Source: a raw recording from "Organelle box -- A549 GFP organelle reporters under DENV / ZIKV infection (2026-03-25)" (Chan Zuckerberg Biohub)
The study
Live human lung adenocarcinoma cells (A549), each well carrying one GFP-tagged organelle marker, were imaged in 3D every 6 h on a spinning-disk confocal. Wells were infected with dengue virus or Zika virus, or left uninfected (two replicate wells). The collection allows organelle reporters and cell appearance to be compared across these conditions.

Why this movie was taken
It is one field of uninfected control well B5, one of many fields and not chosen for what it shows; it may be uneventful. Left: GFP-tagged G3BP1, a marker for stress granules, as a maximum projection that may not span the whole cell depth (gamma 0.7; brightest parts can saturate). Right: label-free phase, one plane, reconstructed from brightfield. No nuclear, membrane or infection channel is shown. Scale 0.353 µm per pixel. There are only 4 frames, at 0, 6, 12 and 18 h after the first frame, so cells can move, divide or detach unseen between them. Bleaching, drift and focus were not corrected. Fields of one well may overlap and are not independent replicates.

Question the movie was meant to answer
Without virus, how is G3BP1-GFP distributed in the cells, and do its pattern or brightness, or the cells' number, shape and arrangement, change over 18 h?

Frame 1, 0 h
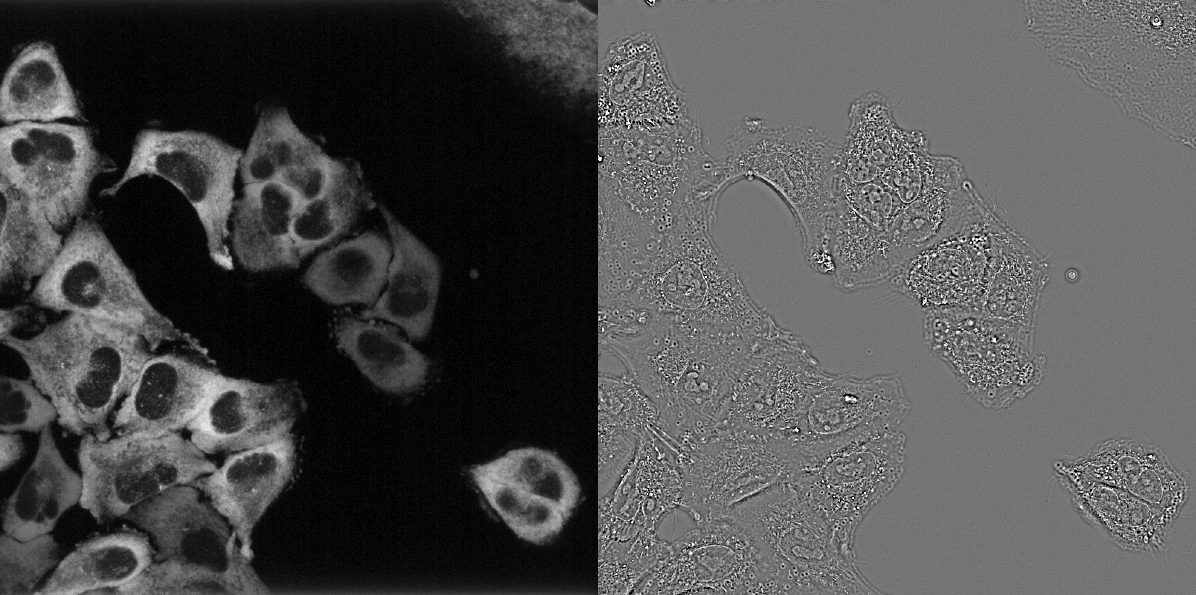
These A549 lung epithelial cells carry GFP-tagged G3BP1, an RNA-binding protein that normally stays dispersed in the cytoplasm. In other work, when stress stalls translation initiation, mRNAs released from ribosomes bind G3BP1 and condense with it into stress granules; dengue and Zika viruses interfere with this response (PMC6613768). These uninfected cells supply the baseline: does G3BP1 stay dispersed over 18 h while the cells move and grow?

At the start, the cells look largely unstressed. G3BP1 fills the cytoplasm almost evenly and is mostly excluded from the nuclei, with no cell showing the many large, bright foci of a full stress-granule response. The few fine specks are ambiguous; those over nuclei could be cytoplasm above or below, merged by the projection. Cells differ in brightness, probably through reporter expression and thickness.

The cells adhere as a loose epithelial sheet with smaller clusters and open substrate between them. One edge cell spans a gap with a smooth concave border, suggesting contractile tension between two anchored ends, and beaded remnants along other margins look like retraction fibres. Several nuclei are lobed or crowded together. Some of this is close packing: a narrow G3BP1-free cleft divides one isolated group into two cells, each with a two-lobed nuclear profile. Elsewhere, without a membrane marker, multinucleate cells and tightly packed neighbours are hard to separate. A very broad, thin, dim cell occupies one corner.

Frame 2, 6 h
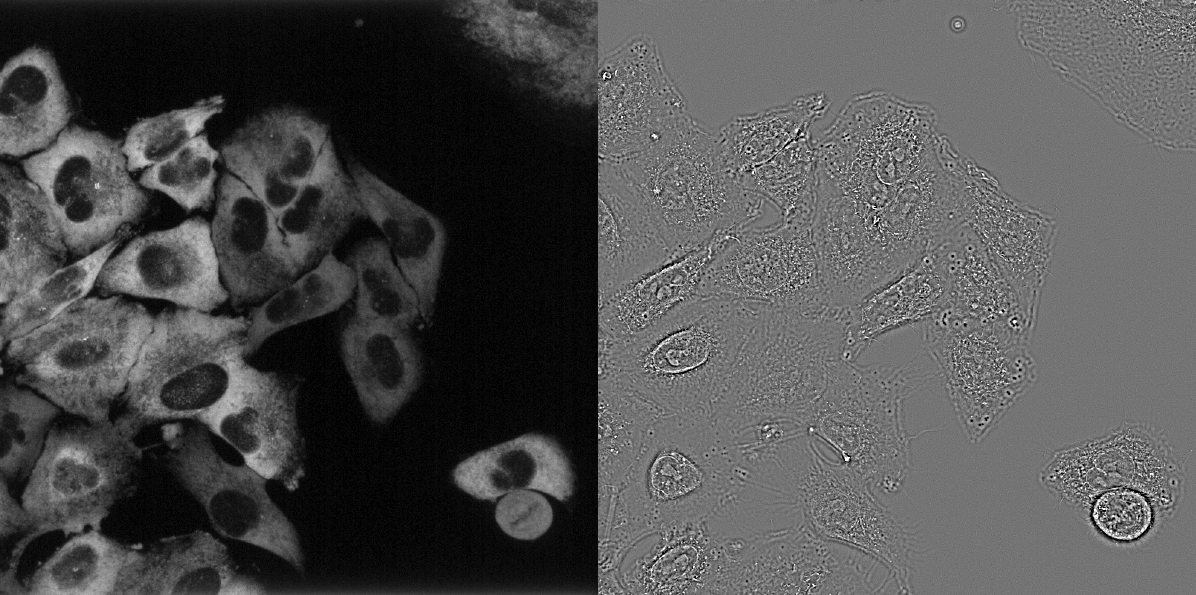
The epithelial sheet closes much of its gap while G3BP1 stays dispersed in the cytoplasm. Cells from the sheet and the neighbouring cluster have spread and shifted until they touch, and the arched free edge is gone; reporter-filled cells now cover about 47% of the field, up from 41%. Crawling and spreading probably drive this, perhaps helped by edge contraction; six-hour sampling cannot separate them. Two small, compact cells now lie near the former bridging cell and could be its daughters. The three dim cells at the outer edge have likewise become four, two of them narrow and close to where one compact cell sat, so a division is likely there too, but neither was seen.

In the isolated pair, one cell has rounded up and G3BP1 fills nearly all of it, with a faint bar across the middle. This fits metaphase: the nuclear envelope has broken down, letting cytoplasmic G3BP1 surround the aligned chromosomes. Its neighbour remains flat and keeps a two-lobed nucleus that still excludes G3BP1.

A few cells show small bright specks, and one has a brighter perinuclear rim, but none has widespread stress granules. The cells therefore remain motile and proliferating, without a full stress response.

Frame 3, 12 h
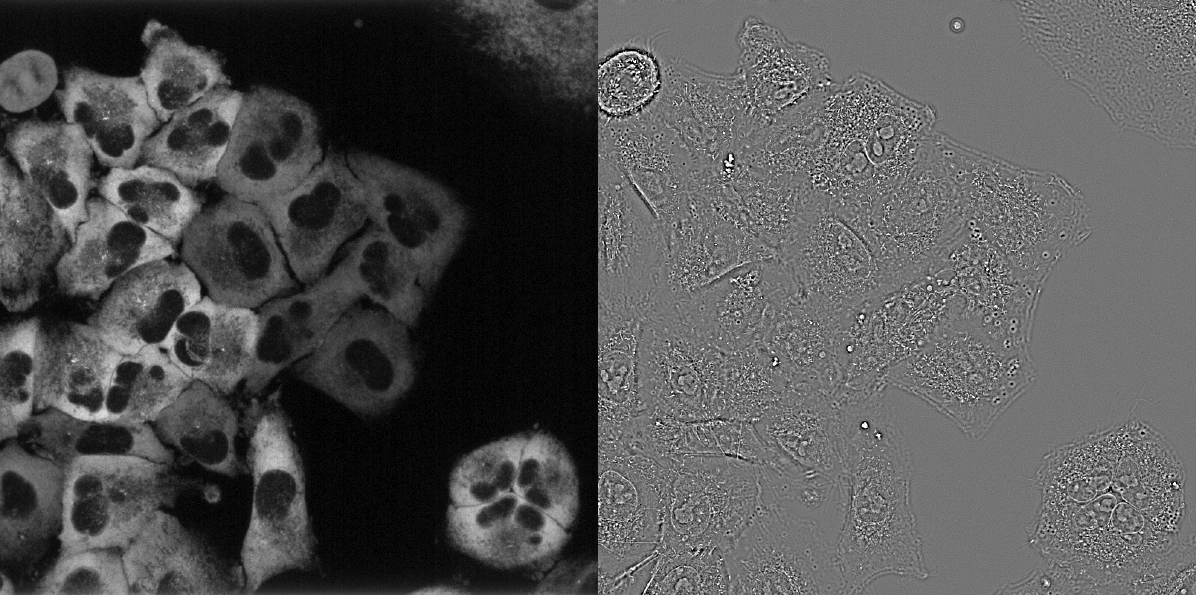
The isolated pair has become a compact colony of three cells. Three clefts meet near its middle: two cells carry mirror-image, two-lobed nuclei, while the third holds two large nuclear profiles and a small round satellite with no cleft between them. The cell in metaphase at 6 h has left mitosis, and G3BP1 is excluded from all the nuclei, as expected once nuclear envelopes re-form. The simplest reading is that it divided into the mirror-image pair while its neighbour, already two-lobed, did not divide. Alternatively, the neighbour divided unseen and the mitotic cell failed cytokinesis and became binucleate; these frames cannot decide. A dimmer cell now touches the colony from the field edge.

Another cell at the sheet's margin is rounded and slightly elongated, with G3BP1 throughout except for two parallel dark bars about 9 µm apart. This fits anaphase, with the two chromosome sets moving apart along the cell's long axis.

The sheet now holds more, smaller and more tightly packed cells, consistent with proliferation plus migration. Dim cells cluster along its outer edge, possibly relatives sharing low reporter expression.

Bright specks now sit beside the nuclear indentations in several cells. This organelle-rich region could contain autofluorescent lysosomes or tiny G3BP1 foci; the marker alone cannot tell. G3BP1 otherwise remains dispersed, so the cells keep proliferating without a full stress-granule response.

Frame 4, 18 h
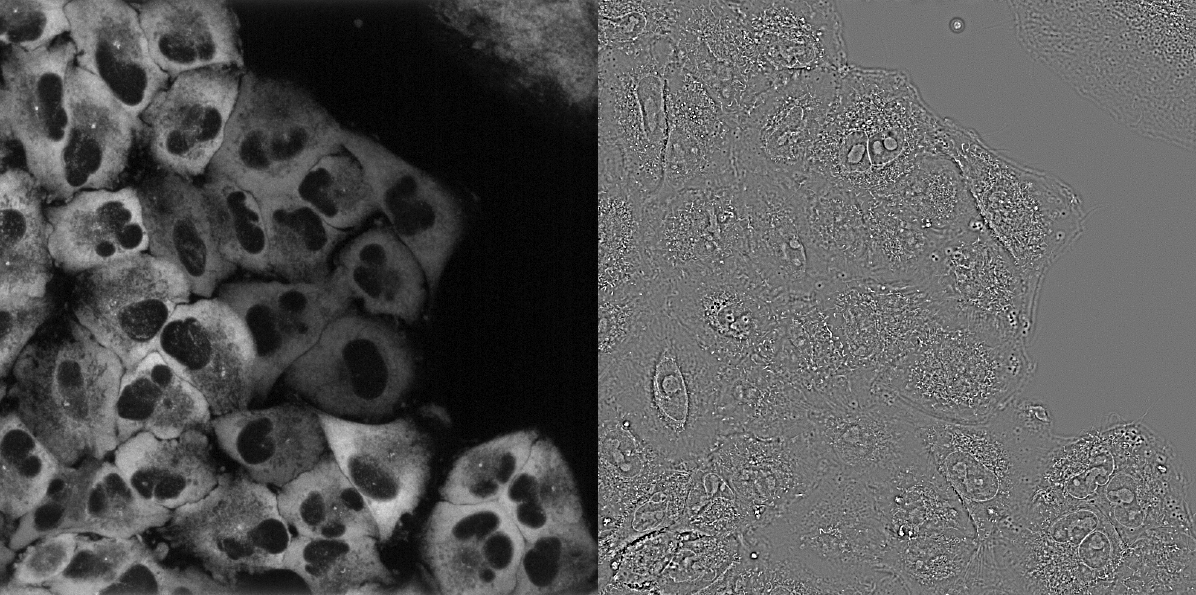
The epithelial sheet keeps filling open substrate, and reporter-filled cells now cover about 70% of the field, up from 55%. The dim outer margin has hardly advanced; the growth comes from beside and behind it. The bright, elongated edge cell has broadened into a wedge against its dim neighbours, and cells now fill the space behind it. Between this cell and the colony, phase shows a thin, G3BP1-poor lamella, so sheet and colony are probably already in contact.

The colony's three cells have flattened and enlarged, their nuclei drawing away from the shared centre as in post-mitotic respreading. The cell with two large nuclear profiles keeps both, and its small satellite, in one undivided cytoplasm. A fourth cell with a single large nucleus now abuts them, most likely the neighbour that touched the colony at 12 h rather than a new daughter. Migration, spreading and division probably all contribute. Among the dim cells, more and smaller neighbours with deeply lobed nuclei suggest divisions within that group, though none was caught. The cell in apparent anaphase at 12 h is no longer recognisable, so its daughters cannot be assigned.

One dim edge cell keeps a large nucleus beside a separate round lobe, supporting stable nuclear irregularity within a living cell rather than overlapping neighbours or acute fragmentation. In a brighter cell, a deeply folded nucleus now looks fuller; thin G3BP1 lines across it may mark cytoplasm in remaining folds.

Juxtanuclear specks persist without spreading, and G3BP1 stays largely cytoplasmic and dispersed. At these four time points, the uninfected cells therefore crowd and reorganise without an evident full stress-granule response, though brief granules between frames would be missed.

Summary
G3BP1 is an RNA-binding protein that stays dispersed in the cytoplasm during active translation; in other work, it condenses with released mRNAs when stress stalls initiation. In these uninfected A549 cells it stayed mostly dispersed at every time point, while the cells reorganised around it. At 0 h they formed a loose sheet, a separate cluster and an isolated pair. By 6 h sheet and cluster had met, and one cell of the pair had rounded up, with G3BP1 throughout and a faint central bar, as expected in metaphase. By 12 h that pair was a compact three-cell colony with G3BP1 excluded from its nuclei again: most simply, one division, although an unseen division of the neighbour plus failed cytokinesis in the mitotic cell would look alike. Another cell had rounded at the sheet's margin with two parallel dark bars, as in anaphase. By 18 h the colony had flattened and been joined by a fourth cell, probably a neighbour seen at the field edge at 12 h, and a thin lamella from the sheet appeared to reach it. Division, spreading and migration, including entry from outside the field, probably all contributed to crowding.

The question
The movie answers this partly. In all four frames G3BP1 is cytoplasmic, largely diffuse and excluded from interphase nuclei; it fills the whole cell only in the rounded cells at 6 and 12 h. No cell shows a full stress-granule response. Small specks are present throughout and clearest beside nuclei at 12 and 18 h; similar sparse specks occur in an uninfected field from another well, so they belong to the baseline, but their identity is unknown. Mean brightness within the cell-covered area stays within about 10% of its starting value, with no steady decline, though bleaching and focus were uncorrected. The cells rise from roughly 25 to roughly 40, counting those cut by the field edge, and the covered area rises from about 41% to 70%, so the gaps narrow. Transient granules, or those outside the projected depth, could be missed, and one field cannot represent the well.

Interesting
1. Many nuclei are lobed or clustered at every time point, in cells that remain spread and attached. One colony cell holds two large nuclear profiles and a small satellite at both 12 and 18 h, with no visible cleft between them, so it is probably binucleate or deeply lobed. Chromosomal instability, a weak lamina or failed cytokinesis could each produce this. I am confident of the shapes but not the cause. DNA, lamin and membrane labels with frames every few minutes would show whether lobes arise at mitotic exit.

2. A group of dim cells persists at the sheet's outer edge from 0 to 18 h and grows from about six to about nine cells, probably by divisions between frames. They may be relatives inheriting low reporter expression. Edge flattening is an alternative, although the exposed isolated colony is brighter, which weakens it. My confidence is moderate. Lineage tracking with a second, constitutive volume marker would test this, and low expression could also affect how readily granules are detected.

3. The huge, thin, dim corner cell barely advances while the sheet expands. It may be polyploid or senescent, but this is speculative because most of it lies outside the field. DNA content, EdU incorporation and senescence-associated β-galactosidase would distinguish these states.

